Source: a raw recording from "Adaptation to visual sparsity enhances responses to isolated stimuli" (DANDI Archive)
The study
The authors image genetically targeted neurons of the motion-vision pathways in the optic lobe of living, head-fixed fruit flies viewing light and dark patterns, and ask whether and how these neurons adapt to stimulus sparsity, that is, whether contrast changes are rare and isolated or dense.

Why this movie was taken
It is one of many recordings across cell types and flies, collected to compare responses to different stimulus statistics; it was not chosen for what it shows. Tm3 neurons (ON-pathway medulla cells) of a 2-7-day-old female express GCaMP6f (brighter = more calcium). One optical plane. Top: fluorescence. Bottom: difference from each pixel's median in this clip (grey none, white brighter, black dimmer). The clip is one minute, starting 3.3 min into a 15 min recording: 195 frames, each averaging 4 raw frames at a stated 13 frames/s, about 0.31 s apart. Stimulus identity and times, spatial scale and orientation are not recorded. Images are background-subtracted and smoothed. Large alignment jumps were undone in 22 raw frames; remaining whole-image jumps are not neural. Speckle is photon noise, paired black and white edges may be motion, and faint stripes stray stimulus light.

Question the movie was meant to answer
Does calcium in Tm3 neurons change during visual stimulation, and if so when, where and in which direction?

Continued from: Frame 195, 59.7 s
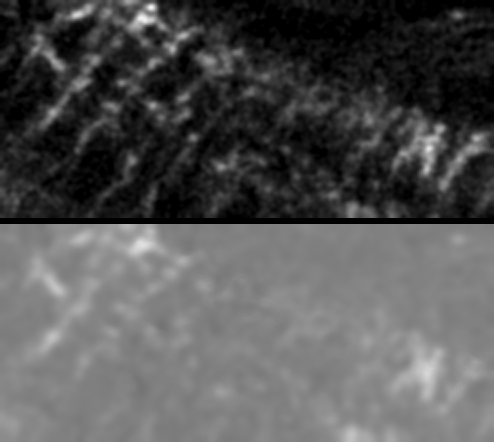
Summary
Tm3 neurons relay brightness increases through the medulla. In other work, light silences glutamatergic L1, releasing Tm3 from inhibition, with GABA-dependent steps contributing [PMC6845231]; Tm3 depolarises, calcium enters, and its terminals help excite T4. Here, GCaMP6f reports calcium rising and falling repeatedly in a fixed order across the neuropil: fork, neighbouring band, mid-band, cluster, then oblique processes. The cluster follows the fork by about 0.4 s and the outermost obliques by 0.6 to 0.7 s, from the first clear passage (5.5 to 6.2 s) to the last (58.2 to 59.1 s). Successive rises overlap, so the two ends often seem to alternate. Strong passages ran at 23.7 to 24.3, 27.4 to 28.0, 41.2 to 41.8 and 48.9 to 49.8 s, the last two giving about equally strong shared peaks. Lows travelled the same way, as at 33.5 to 34.8 s, with recovery fork-first by 35.7 s. Probably an irregular light and dark pattern moving in one direction drove neighbouring columns in turn.

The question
Yes for calcium change, time, place and direction; not for its cause. Tm3 calcium rises above the clip median, roughly doubling or more locally, in brief events lasting from under a second to about a second, which overlap into longer spells. Each starts at the fork side and crosses to the obliques. Across the clip, the obliques' calcium follows the fork's closely when shifted by 0.6 s (correlation 0.86) and poorly without a shift (0.37). Motion or focus cannot produce so ordered a delay, and most frames stay in register; the tissue was bodily displaced at 0.0 to 0.6 and 12.9 to 13.5 s, and focus makes amplitudes at 51.1 and 56.6 s less certain. Falls below median are widespread at 1.2 to 4.6, 14.5 to 15.7 and 33.8 to 34.8 s, but the median includes responses, so these may be rest rather than inhibition. Average fluorescence of the brighter arbors about doubles between the first 16 s and the last 18 s, lows as well as highs. The imaged plane differs slightly early on, so this may be focus, slow calcium change or both. Without stimulus times, the movie cannot show which changes light caused, their latency, or any adaptation to sparsity.

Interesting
1. Shallow and deep arbors often brighten and fade together (28.0, 42.5, 49.8 s), and places with equal delay line up along the oblique neurites. Depolarisation may spread through each Tm3 neuron along its column, serving several layers at once. Fairly sure of the co-activity, less that the arbors share a neuron. Test: label single Tm3 cells sparsely and image calcium and voltage at each depth.

2. The oblique processes flare strongly again within about 0.6 to 1.5 s (49.8, 51.4, 52.0, 53.5 s). Tm3 may recover quickly, so any slower adaptation would not abolish responses. Fairly sure of the repeats; focus makes their relative sizes uncertain. Test: paired flashes at varied intervals with faster imaging.

3. The order and delay do not change during the minute, although the timing of rises is irregular. This suggests a pattern drifting one way at steady speed sets the sequence, with Tm3 acting as a column-by-column readout. Very sure of the order; moderately sure it is visual, since an internal wave was not excluded. Test: reverse the pattern's direction, change its speed, and compare with darkness and with L1 silenced.

